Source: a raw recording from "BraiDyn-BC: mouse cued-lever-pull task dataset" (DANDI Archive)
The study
An open collection pairing wide-field cortical calcium imaging with behaviour while 25 water-restricted, head-fixed mice learned over 15 sessions to pull a lever with the right forelimb within 1 s of a tone and hold it for water. This is one recording of many, not chosen for its content.

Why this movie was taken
It samples training day 4 in an awake female VGluT1-Cre::Ai162 mouse, 114 days old. GCaMP6s in excitatory neurons reports population calcium, not single cells, through intact skull. Olfactory bulbs top, visual cortex bottom, left hemisphere left. Left panel: blue-excited fluorescence. Right panel: blue minus violet dF/F against each pixel's 25th percentile in the clip, -3.6% (black) to +20.5% (white); some blood-flow signal remains on vessels. Each frame averages 9 raw frames (about 0.3 s); 0 to 59.4 s; motion-corrected by the authors, no bleaching correction; spatial scale not recorded. Tones: 3.8, 15.0, 53.1 s (pull too short, no water) and 30.1, 59.0 s (successful); water 30.4, 59.2 s. Pulls start at 4.0, 9.3, 15.1, 20.0, 24.7, 30.3, 37.7, 41.9, 46.6, 47.5, 53.2, 59.1 s; licking accompanies most pulls.

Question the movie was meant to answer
Does activity across dorsal cortex change around tones, pulls, licking and water, and if so where and when?

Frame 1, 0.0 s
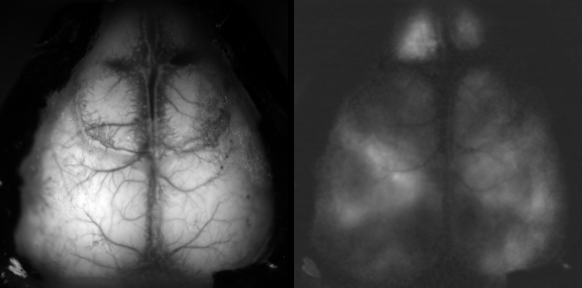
Excitatory neurons across both cerebral hemispheres and the olfactory bulbs carry GCaMP6s, so each patch of the dF/F map reports summed calcium from many cell bodies and their processes, mostly in the upper layers. Sensory areas receive thalamic input and exchange signals with frontal motor, parietal and retrosplenial cortex, and callosal axons link the two sides. A right-forelimb pull should engage left motor and forelimb somatosensory cortex most directly, while licking recruits orofacial areas on both sides. The experiment asks how tone, pull, lick and water reshape this network while the mouse is still learning the task.

No tone or pull has yet occurred in the clip, but the cortex is already active. Calcium is raised in an oblique band across left central-to-lateral cortex, probably somatosensory and neighbouring parietal areas, and more diffusely in right central and posterolateral cortex. Frontal motor areas and the midline posterior cortex, likely retrosplenial, stay near baseline. Both bulbs are elevated, the left more, perhaps through sniffing or odour input. This patchy, asymmetric pattern fits ongoing activity in an awake animal, possibly from whisking or posture, though movement just before the clip could also have left slowly decaying GCaMP6s signal.

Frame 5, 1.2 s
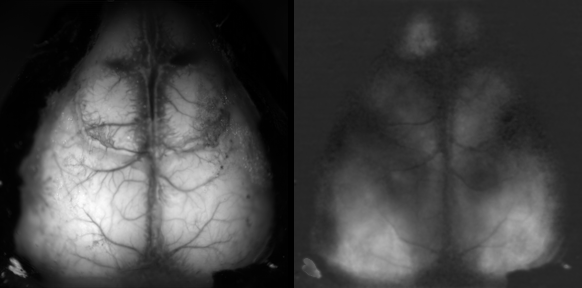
The cortex switches spontaneously from a somatosensory-parietal pattern to a bilateral visual one, more than 2 s before the first tone or pull. The left central band fades in place over about 0.6 s without spreading, as expected if its neurons had largely stopped firing and GCaMP6s was unbinding calcium, which supports the decaying-signal reading. Midline posterior cortex, probably retrosplenial, dips too, suggesting a brief network-wide lull.

By 0.9 s, excitatory neurons in posterior cortex, mainly visual areas, rise sharply on both sides within one averaged frame, while anterolateral cortex reaches its low. By 1.2 s activity extends forward and laterally from the visual areas, and medial frontal and retrosplenial cortex rise modestly. Such near-simultaneous onset suggests shared drive, perhaps visual thalamic input from a light change or eye movement, or an internally generated event; callosal coupling could help match the sides. The bulbs decline throughout, probably as a separate input wanes.

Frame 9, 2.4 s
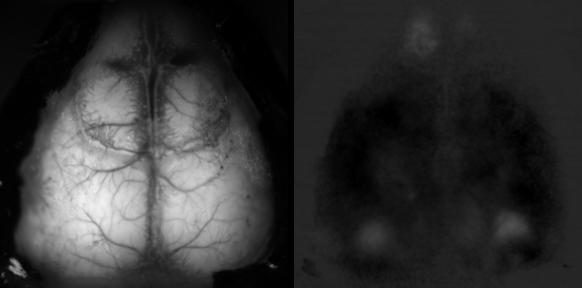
The cortex ends the visual event and drops into a brief, widespread quiet state, still before the first tone or pull. As visual areas fade by 1.5 s, frontal motor cortex becomes slightly more active on both sides, so the peak passes from back to front, perhaps through cortico-cortical or shared thalamic drive. By 1.8 s nearly the whole dorsal cortex has fallen together, and by 2.1 s frontal and lateral areas lie well below their reference level. Because that reference includes ongoing firing, the dip probably means that excitatory neurons fire less than usual, through withdrawn input or recruited inhibition; imperfect blood-flow subtraction could deepen it.

Out of this lull, small matching foci appear in posterolateral, probably visual, cortex at 2.1 s and strengthen by 2.4 s, the right one more, while frontal cortex partly recovers. Such local, paired activation suggests a new event, not leftover calcium. The bulbs keep declining slowly without sharing the cortical dip, supporting separate control.

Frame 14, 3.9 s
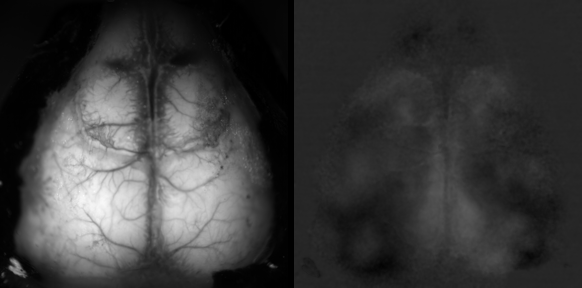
Cortical activity shifts from visual areas to a bilateral frontal-retrosplenial network, and the shift starts before the tone. The paired posterolateral foci strengthen in place to about 2.7 s, hold until 3.0 s, then fade by 3.3 s, confirming a second, brief visual event. Medial posterior cortex, probably retrosplenial, is low during that event, then begins rising at 3.3 s and is clearly active on both sides by 3.6 s, together with frontal motor cortex and a left lateral, probably somatosensory, patch.

Because the tone comes at 3.8 s and the pull at 4.0 s, the earliest rise cannot be a response to either; averaging leaves the 3.6 s frame less certain. Arousal, body movement or preparation for a self-timed pull could drive it, and the short tone-to-pull gap fits the last. By 3.9 s the midline activity persists while frontal activity becomes more diffuse, with no clear left-forelimb bias yet. The bulbs sink below reference, again independently of cortex.

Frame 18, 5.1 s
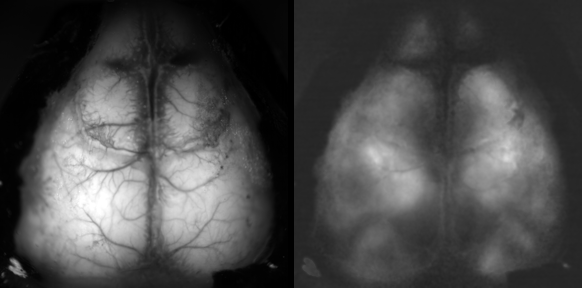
The cortex moves from the frontal-retrosplenial pattern into a strong bilateral sensorimotor response just after the 4.0 s pull. By 4.2 s excitatory neurons across central cortex are already more active; over the next 0.9 s activity builds in frontal motor cortex, in central foci that are probably limb somatosensory cortex, and in neighbouring parietal areas. Medial posterior cortex, probably retrosplenial, falls back by 4.5 s, while visual areas rise only modestly.

A right-forelimb movement alone should favour the left side, yet right frontal and lateral areas respond at least as strongly. Posture, whisking or licking probably adds bilateral motor signals and touch feedback; water cannot contribute, because none was delivered. The continued climb suggests sustained firing, although GCaMP6s lag also stretches the response.

Midline veins flare at 4.2 s and fade by 5.1 s, which fits movement or a venous blood shift, not neurons. Both bulbs rise from 4.8 s, the left more, perhaps with sniffing.

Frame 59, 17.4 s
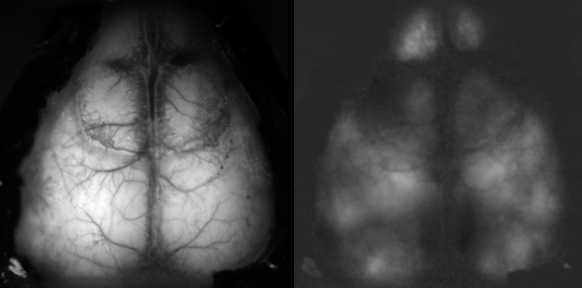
The cortex runs two more pull-linked cycles, one of them uncued, so the sensorimotor pattern is probably tied to movement rather than to sound or chance. After the lever is released at 5.1 s, activity moves backward: frontal cortex fades while visual cortex, probable whisker somatosensory cortex and both bulbs peak near 6 s. Whisking and sniffing are coordinated by linked brainstem circuits (PMC4887653), so a burst of both after release could explain this.

Paired anterolateral frontal areas rise from 7.5 s, almost 2 s before the 9.3 s pull, perhaps preparing a pull or lick, while left visual cortex lies well below reference. By 9.9 s frontal and limb areas are strongly active, the right more, which right-limb feedback alone would not produce. The bulbs climb again around and after release at 10.2 s.

Visual areas fall at 12.9 s, then surge on both sides at 14.4 s by about 20%, 0.6 s before the tone, so the tone cannot be the cause; an eye movement or light change could be. The 15.1 s pull brings the sensorimotor response and venous flare back. Around release at 16.1 s the left limb area takes the lead, now as right-limb feedback predicts, and the bulbs climb; frontal activity fades by 17.4 s. There was no water.

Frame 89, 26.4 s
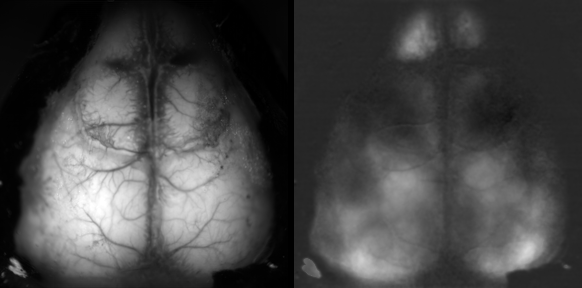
The cortex produces its bilateral sensorimotor response twice without a tone, at the 20.0 and 24.7 s pulls; this ties it to movement, or to the licking that accompanies these pulls, more than to sound. From a low state at 18.9 s, paired retrosplenial strips rise at 19.5 s, 0.5 s before the first pull and while limb cortex is still below reference, as before the 4.0 s pull. That pull lasts only 0.4 s, yet limb activity climbs until 21.0 s, probably through licking, posture and touch feedback. It collapses by 21.9 s into a nearly cortex-wide trough at 22.5 s, probably withdrawn drive or recruited inhibition. Visual cortex then reactivates, mainly on the left, by 23.1 s.

At 24.0 s paired anterolateral frontal areas are strongly active, 0.7 s before the second pull. They may be preparing a self-timed pull or lick, but they have largely faded by 24.6 s, so an unrelated event or earlier orofacial movement is possible. Retrosplenial activity follows from 24.3 s.

By 25.2 s frontal and central cortex are active on both sides. At 25.8 s, just after release, the left limb area leads and whisker and visual cortex near their peak; by 26.4 s frontal cortex is quiet. The bulbs are low before each pull and climb after release, supporting a link with sniffing.

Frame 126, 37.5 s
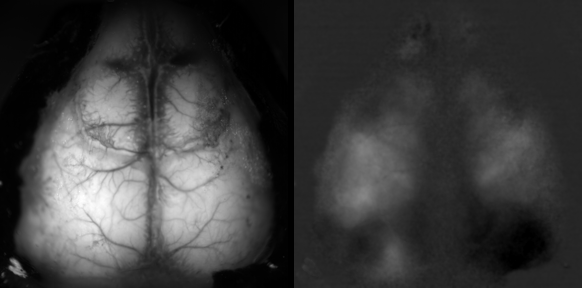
The cortex enters the first rewarded trial through a visual and then a frontal phase, and its sensorimotor response lasts for as long as the mouse holds the lever. Anterolateral frontal areas rise from 28.5 s, and at 29.4 s visual cortex surges, mainly on the left; both precede the 30.1 s tone, so they may reflect preparation and eye movement. After the 30.3 s pull, frontal and limb cortex rise on both sides with a venous flare, and frontal cortex peaks at about 31 s, the right more.

The lever is held for 3.0 s with near-continuous licking, against 0.4 to 1.1 s in earlier pulls. Frontal activity declines through the hold while limb areas stay active, then rise again at 33.6 s, just after release. Limb activity ends about 1.5 s after release, as after the unrewarded pulls, so holding and licking explain the length without a reward signal.

Weaker activity then remains in lateral, probably somatosensory, cortex, while retrosplenial cortex stays low. A left medial visual focus strengthens from 36.0 s while right visual cortex sinks into a deep trough by 37.5 s, recalling 12.9 s. The bulbs stay fairly low during the hold, peak after release at 34.2 s and again at 36.0 s, then fall to near reference.

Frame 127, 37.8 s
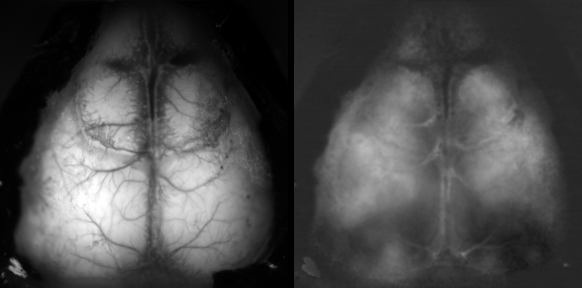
The cortex switches abruptly into its bilateral sensorimotor state as the uncued 37.7 s pull begins, again without a tone to drive it. Within one averaged frame, excitatory neurons in frontal motor cortex rise on both sides and join the lateral and central activity already present, probably in somatosensory cortex. Because GCaMP6s rises slowly, some of this firing probably began with the motor command or just before the pull, with touch and posture feedback following. Right frontal cortex is at least as active as left, and the strips beside the midline stay weaker, so a right-forelimb signal does not yet stand out; licking or whisking probably contributes.

The right visual trough becomes much shallower but remains the lowest cortical region, so its drive may be returning. Midline and bridging veins flare sharply, as at earlier pulls, so tissue movement or a blood shift may inflate part of this widespread jump, including the slight rise in the bulbs.

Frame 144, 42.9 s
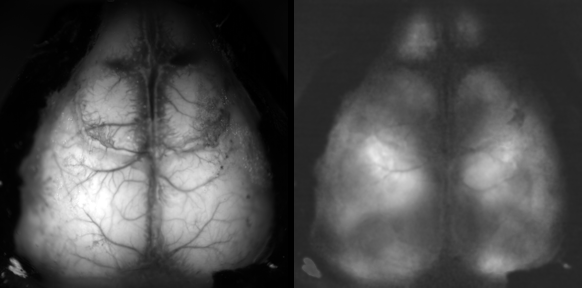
The cortex completes one pull-linked cycle and starts another, both without tone or water. By 38.7 s activity concentrates in central foci, probably limb somatosensory cortex, with the left stronger; this lead is greatest at 39.3 s, just after the lever is released at 38.9 s, so touch and posture feedback from the returning right limb may drive it. Visual cortex recovers too. Frontal motor cortex is quiet by 39.6 s, and by 40.2 s most of the cortex has dropped to a low state, except for central foci that persist, the left more, and suggest lingering posture or touch input.

At 41.1 s, 0.8 s before the next pull, paired strips of probable retrosplenial cortex rise, and right visual cortex gains activity. Similar retrosplenial rises preceded the 4.0, 20.0 and 24.7 s pulls, so it may reflect arousal or preparation, though it does not prove either. The pull at 41.9 s replaces this pattern with broad activation, accompanied by another venous flare. By 42.9 s the left limb areas lead, now including a strong anterolateral focus, probably forelimb cortex, while frontal activity is weaker.

The bulbs peak near 39.6 s, after release, fall to a minimum just before the next pull and recover, again consistent with movement-linked sniffing.

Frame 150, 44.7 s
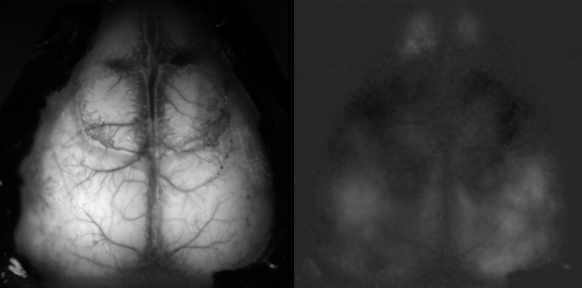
The cortex shuts down its pull-linked response from front to back, then begins a retrosplenial event. At 43.2 s, about 0.5 s after the lever is released, excitatory neurons in probable whisker somatosensory and visual cortex gain activity on both sides to about 9 to 13%, while anterolateral frontal cortex is already fading. A similar posterior rise followed earlier releases, so whisking, posture or limb feedback may drive it. The frontal areas fall below reference by 43.8 to 44.1 s, left first, probably as motor drive is withdrawn or inhibition outlasts it.

The left forelimb focus dims from 43.2 s, but a compact right central focus, perhaps hindlimb cortex, stays active through 43.8 s. The left lead is therefore brief, and posture feedback may sustain the right side. By 44.4 s central cortex is quiet, leaving activity in lateral, perhaps whisker or auditory, and right posterolateral cortex.

At 44.7 s paired retrosplenial strips rise, with right posterolateral activity still present. The next pull is 1.9 s away, so this may be a rebound after the lull as easily as preparation. The bulbs peak near 43.2 to 43.5 s, together with the posterior rise, then decline.

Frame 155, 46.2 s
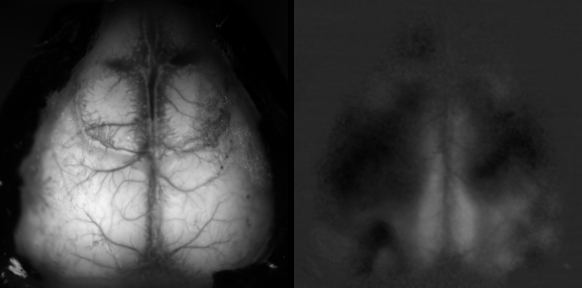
The cortex falls into another widespread low state, from which a strong, selective retrosplenial event emerges about 0.4 s before the uncued 46.6 s pull. The weak midline activity seen at 44.7 s is largely gone by 45.3 s, so that was a separate, brief event and unlikely to be preparation for this pull.

Visual cortex drops first, forming paired troughs at 45.3 s; by 45.6 s frontal and lateral areas follow, probably through withdrawn drive or recruited inhibition. Right medial posterior cortex recovers by 45.9 s while left visual cortex stays low. By 46.2 s excitatory neurons in both retrosplenial areas rise sharply, with weaker activity reaching forward into medial frontal cortex, while lateral sensorimotor cortex remains suppressed. The strips flank the darker midline vein, which favours neural activity over a venous flare.

This is the fifth clear rise of this kind before a pull (4.0, 20.0, 24.7, 41.9 and now 46.6 s), strengthening the link to preparation or arousal, though the 44.7 s event shows that it can occur without an immediate pull. The bulbs decline steadily, the left falling below reference.

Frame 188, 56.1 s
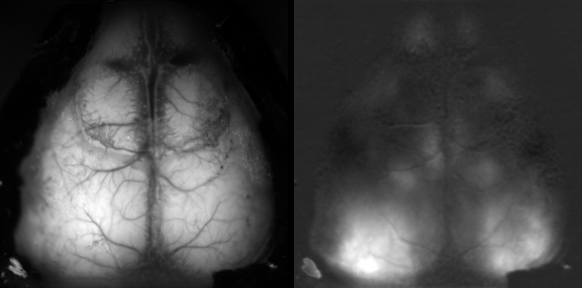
The cortex runs two pull-linked episodes, and the second again begins in frontal cortex before the tone. The uncued pulls at 46.6 and 47.5 s merge into one long response: frontal cortex leads, limb areas peak at 48.0 s, and after release at 48.2 s probable whisker cortex peaks at 48.9 s, with the bulbs reaching their highest level so far at 49.2 s. This strengthens the link between release, whisking and sniffing. The cortex is quiet by 50.4 s.

Anterolateral frontal areas rise briefly with retrosplenial cortex at 51.9 s, dip, then are strongly active on both sides by 52.8 s, repeating the 24.0 s pattern and strengthening the case for preparing a pull or lick. The pull follows the 53.1 s tone by only 0.1 s, so it was probably self-timed. Retrosplenial activity is weak at 52.8 s and jumps only as tone and pull arrive.

By 53.4 s activity is broad, with another venous flare. By 54.3 s the left medial limb focus leads, while right cortex leads in the more lateral forelimb area, so right-limb feedback is not the only drive. Frontal cortex falls to or below reference by 55.5 s, leaving compact bilateral central foci.

At 56.1 s both visual areas surge, the left more, without a tone or pull. Altered visual input, arousal or internal rebound could drive this.

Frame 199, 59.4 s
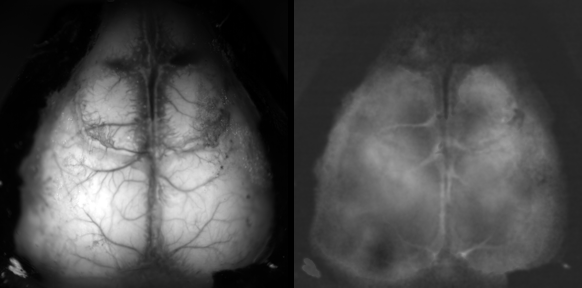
The cortex falls from the visual surge into a deep lull, then reactivates through frontal and retrosplenial areas into the rewarded pull. By 56.7 s visual activity has collapsed, leaving weaker bilateral strips of probable retrosplenial and medial frontal cortex, which fade by 57.3 s. Both visual areas sink into troughs at 57.6 s, probably through withdrawn drive or recruited inhibition, while faint paired limb foci come and go; by 58.2 s most of the cortex is low.

At 58.5 s retrosplenial excitatory neurons rise on both sides with weak frontal activity, and by 58.8 s frontal motor cortex is stronger, as before the 4.0 s pull. Because the rise begins before the 59.0 s tone and 59.1 s pull, neither can have caused it, which fits preparation or arousal.

By 59.4 s activation is broad, with the left limb-parietal band leading, a left visual trough persisting and veins flaring. Water came only 0.2 s earlier, so this resembles unrewarded pulls and cannot reveal a reward effect. The bulbs again dip beforehand and begin recovering.

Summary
Excitatory neurons of dorsal cortex alternate between a broad, bilateral sensorimotor state and quieter intervals with brief visual or retrosplenial events. Left central cortex shows 11 pull-linked bands for 12 pulls (those at 46.6 and 47.5 s share one), plus activity already fading at 0 s. Frontal motor and limb cortex rise together around the pull, probably through motor commands, licking and body feedback. Frontal activity fades first; around or after lever release, limb areas often lead on the left (16.5, 39.3, 54.6 s), and probable whisker cortex and both bulbs peak. In the ten complete cycles, limb activity ends 1.3 to 2.1 s after release, so its length follows the hold: the rewarded response (30.3 to 34.8 s) is long because that lever was held for 3.0 s. Widespread lulls often follow (22.5, 45.6 s). Visual cortex surges between pulls (0.9, 14.4, 23.1, 29.4, 56.1 s), while retrosplenial cortex rises before several pulls (3.6, 19.5, 41.1, 46.2, 58.5 s).

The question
Partly answered. Activity clearly changes around pulls: frontal, limb and parietal cortex rise on both sides within about 0.3 to 0.6 s (4.2, 37.8, 53.4 s) and decline after release. Uncued pulls (9.3, 20.0, 24.7, 37.7, 41.9, 46.6 s) show that a tone is not required. Tone effects cannot be isolated here, because each pull follows its tone within 0.1 to 0.3 s; another mouse that ignored 12 tones showed an average rise of at most about 3%. Licking cannot be separated from pulling, and in an earlier session of this mouse licking without a pull gave a similar bilateral response. No reward effect is shown: the one complete rewarded trial ended, relative to release, like the others, and the movie ends just after the second. Venous flares may inflate onsets (4.2, 42.0, 59.4 s).

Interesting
1. Retrosplenial cortex rises before pulls. It exceeded 2% in the second before 8 of 11 pull episodes, against about one in five quiet windows, although two of those eight coincide with visual surges. Another session of this mouse shows the same tendency. It could reflect arousal or preparation. Confidence is moderate that it is pull-related and low on its role: 44.7 s lacks an immediate pull. Align many sessions to self-timed pulls with pupil and body video, then silence this area briefly.

2. Both bulbs are low before most pulls and peak 0.4 to 1.3 s after release, close to the peak in probable whisker cortex, so they are not independent of cortex. Whisking and sniffing are coordinated in rodents (PMC4887653), so a joint bout after release, or once licking stops, is likely. Confidence is high in the timing, low in the cause. Record nasal airflow and whisker video.

3. Visual cortex surges within one frame in quiet periods, by up to 20% at 14.4 s, yet can fall on one side only (right, 37.5 s). Saccades drive mouse visual cortex even without patterned input (PMC9534749), so eye movements are one candidate; lighting or internal events are others. Confidence is high in the pattern, low in the cause. Track both eyes and repeat in complete darkness.

